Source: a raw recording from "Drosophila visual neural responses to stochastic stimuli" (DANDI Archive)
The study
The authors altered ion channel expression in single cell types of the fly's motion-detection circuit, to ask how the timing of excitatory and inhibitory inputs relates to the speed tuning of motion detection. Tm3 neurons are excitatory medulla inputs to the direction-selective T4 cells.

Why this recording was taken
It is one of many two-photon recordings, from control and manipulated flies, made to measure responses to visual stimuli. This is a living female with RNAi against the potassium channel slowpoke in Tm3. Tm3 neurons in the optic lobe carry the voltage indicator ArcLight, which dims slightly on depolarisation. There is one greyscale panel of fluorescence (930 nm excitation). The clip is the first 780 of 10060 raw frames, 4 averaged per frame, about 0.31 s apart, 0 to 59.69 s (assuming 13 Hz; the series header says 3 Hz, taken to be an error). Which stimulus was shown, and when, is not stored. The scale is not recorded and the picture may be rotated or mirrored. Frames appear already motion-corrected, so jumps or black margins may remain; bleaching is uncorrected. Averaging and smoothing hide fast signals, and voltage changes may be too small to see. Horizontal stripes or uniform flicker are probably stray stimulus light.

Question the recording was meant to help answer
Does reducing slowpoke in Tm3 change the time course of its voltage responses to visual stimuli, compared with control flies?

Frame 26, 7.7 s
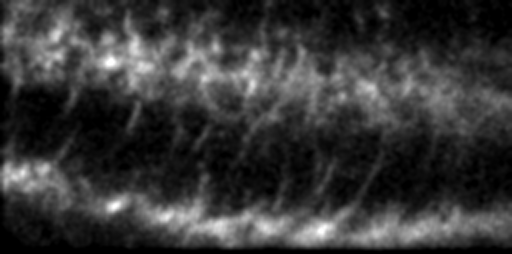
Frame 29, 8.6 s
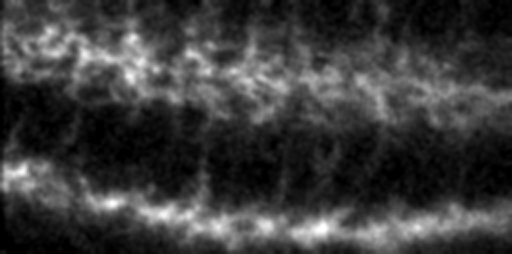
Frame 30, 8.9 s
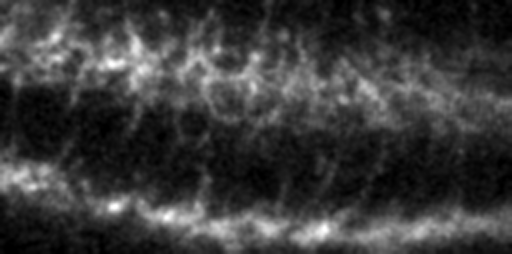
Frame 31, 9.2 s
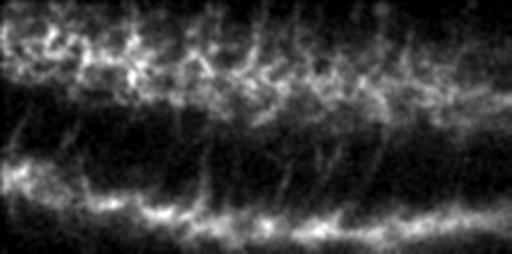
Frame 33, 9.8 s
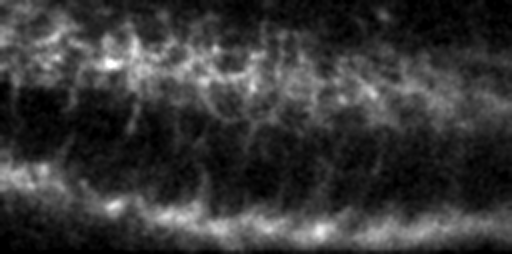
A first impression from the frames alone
A large slow loss of ArcLight signal builds up during the flicker and partly reverses once it ends. Seen: notes report a fall of about a quarter in both layers, then a partial recovery from about 37 s that continues to about 43.7 s. Inference: ordinary irreversible bleaching cannot recover, and the fall looks too large for voltage alone. Activity-linked acidification is attractive because ArcLight is pH-sensitive, and slower repolarisation after slowpoke loss could add to it. Reversible photoswitching of ArcLight by stimulus light, and slow focus drift that happened to reverse, are rivals. If real, the slow shift would change the baseline used for fast voltage responses.

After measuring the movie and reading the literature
Voltage sensor dims during flicker, then partly recovers
In two of two flies filmed from the start of a recording, a glowing voltage sensor in motion-vision neurons dimmed by about a quarter after a flickering stimulus began, and in one of the two it brightened again when the flicker stopped; the cause, perhaps cell acidification, is untested.

Limits first. The cause was not measurable here: no pH sensor, reference dye, blind fly, control fly at recording start or later stimulus block. One prediction, recovery at flicker end, failed in the second fly.

What is seen: Tm3 neurons carry ArcLight, which dims on depolarisation. In the main movie stray stimulus light turns on at 3.7-4.0 s and its flicker ends near 36.5 s. Over that period corrected fluorescence falls 26% (upper layer) and 29% (lower), then rises 17-20%, undoing about half of the loss. A free change-point fit puts recovery at 36.9-37.5 s and the onset at 3.7 s in the lower layer; in the upper layer the onset is not sharp (3.1-9.2 s), and it was already sinking slightly beforehand. The second slowpoke-RNAi fly filmed from raw frame 1 also falls 27%, from 4.3 s, but recovers gradually during the flicker with no break at its end. So the fall is 2 of 2, the flicker-end recovery 1 of 2. Four mid-recording movies lack it, under unknown stimuli.

Instrument causes: noise at matched brightness is unchanged, while a simulated 25% gain loss would be obvious. Texture stays at 0.97-0.99, against about 0.75 in displaced frames. Averaging, contrast mapping and motion correction cannot make such a slow change, but the excerpt cannot tell whether it is peculiar to recording start.

A fast 5% modulation, anti-phase to the light, shows the cells responding as ON cells. Patches with stronger fast responses recover more (partial rho 0.57). A stricter test, allowing for spatial smoothness, finds this in the upper layer only (0.61, p = 0.017; lower -0.27, p = 0.75). Mean stray light after the flicker is not lower than during it, in either fly, so in the main fly recovery follows flicker end, not light end. That speaks against simple photoswitching, although a bright bundle in the second fly also dims by 23%.

Inference: a composite of a few percent voltage, some bleaching and a slow reversible dimming. Acidification is possible (about 30%): ArcLight's protein has pKa about 7.1 and active fly motor terminals acidify by about 0.1 pH with 11 s recovery (PMC4282566). But about 0.24 pH would be needed and the fall is slower than published. Light-driven dark states (30%) and bleaching plus adapting voltage (25%) remain close rivals.

The source paper could not be opened. Practical point: in these two flies the ArcLight baseline at recording start is not stable, and a monotonic bleaching correction would be wrong.

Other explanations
- Photoswitching or dark-state trapping by stimulus light or laser (about 30%). For: the fall starts with the first light in both flies; it also occurs in the bundle; spatial link to neural response holds in one layer of two; GFP-type sensors can photobleach reversibly. Against: main fly recovers under undiminished mean stray light.
- Early bleaching plus sustained or adapting voltage, no pH (about 25%). For: incomplete return; upper layer sinking before onset; step at flicker end; the second fly's recovery during flicker looks like adaptation. Against: ArcLight gives just over 30% per 100 mV, so tens of mV would have to build up over about 10 s; bleaching cannot rise.
- Laser power or start-of-scan transient (about 8%). Both flies share one clock. Against: recovery times differ between them; main break matches flicker end.
- Stimulus-evoked focus shift or brain movement (about 5%; higher in the moving second fly). Against: texture 0.97-0.99 in the main movie.
- Detector gain sag (about 2%). Rejected by noise scaling and flicker amplitude.

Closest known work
Nearest: PMC4282566 (opened): active fly larval motor terminals acidify by about 0.1 pH, onset 1.25 s, recovery 11 s. Same: activity-linked dimming of a pH-sensitive dye with slow recovery. Differs: chemical dye, 2 s electrical stimulation, larval terminals. What is left as new: a stimulus-locked baseline loss of about a quarter with ArcLight in adult visual neurons, cause unproven.
Others: PMC4242678 (opened): ArcLight's protein is pH-sensitive, pKa about 7.1, and its voltage signal is not simply pH; cultured cells. PMC4658195 (opened): over 30% per 100 mV, dark-state fluctuations; oocytes. PMC5987426 (opened; abstract): ASAP sensors bleach reversibly in blue light; different sensor, one-photon light. PMC4429559 (opened): slow ArcLight drift in mouse olfactory bulb, but an increase presumed intrinsic. PMC10823906 (opened): ArcLight review, minimal bleaching; nothing comparable in the passages read.

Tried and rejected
- Detector gain: noise test with simulated 25% loss as positive control: rejected.
- Focus and lateral drift: texture test with displaced frames as positive control: rejected in the main movie.
- Additive stray light: subtraction makes the fall larger: rejected.
- Mean-light photoswitching: light does not drop at recovery: disfavoured, not excluded.
- Local link to neural response: patch test positive for recovery, but the smoothness-aware test holds in 1 of 2 layers: not established.
- Recovery at flicker end as a general rule: 1 of 2 flies: claim narrowed.
- Dips in controls as the same event: motion: rejected.
- Data handling: 4-frame averaging aliases the flicker frequency but cannot make a 10-30 s change in mean; fixed display contrast was inverted and saturation is 0.03%; stored motion correction moves pixels and left texture intact. The 60 s excerpt cannot show whether later blocks repeat it or whether it is special to recording start.

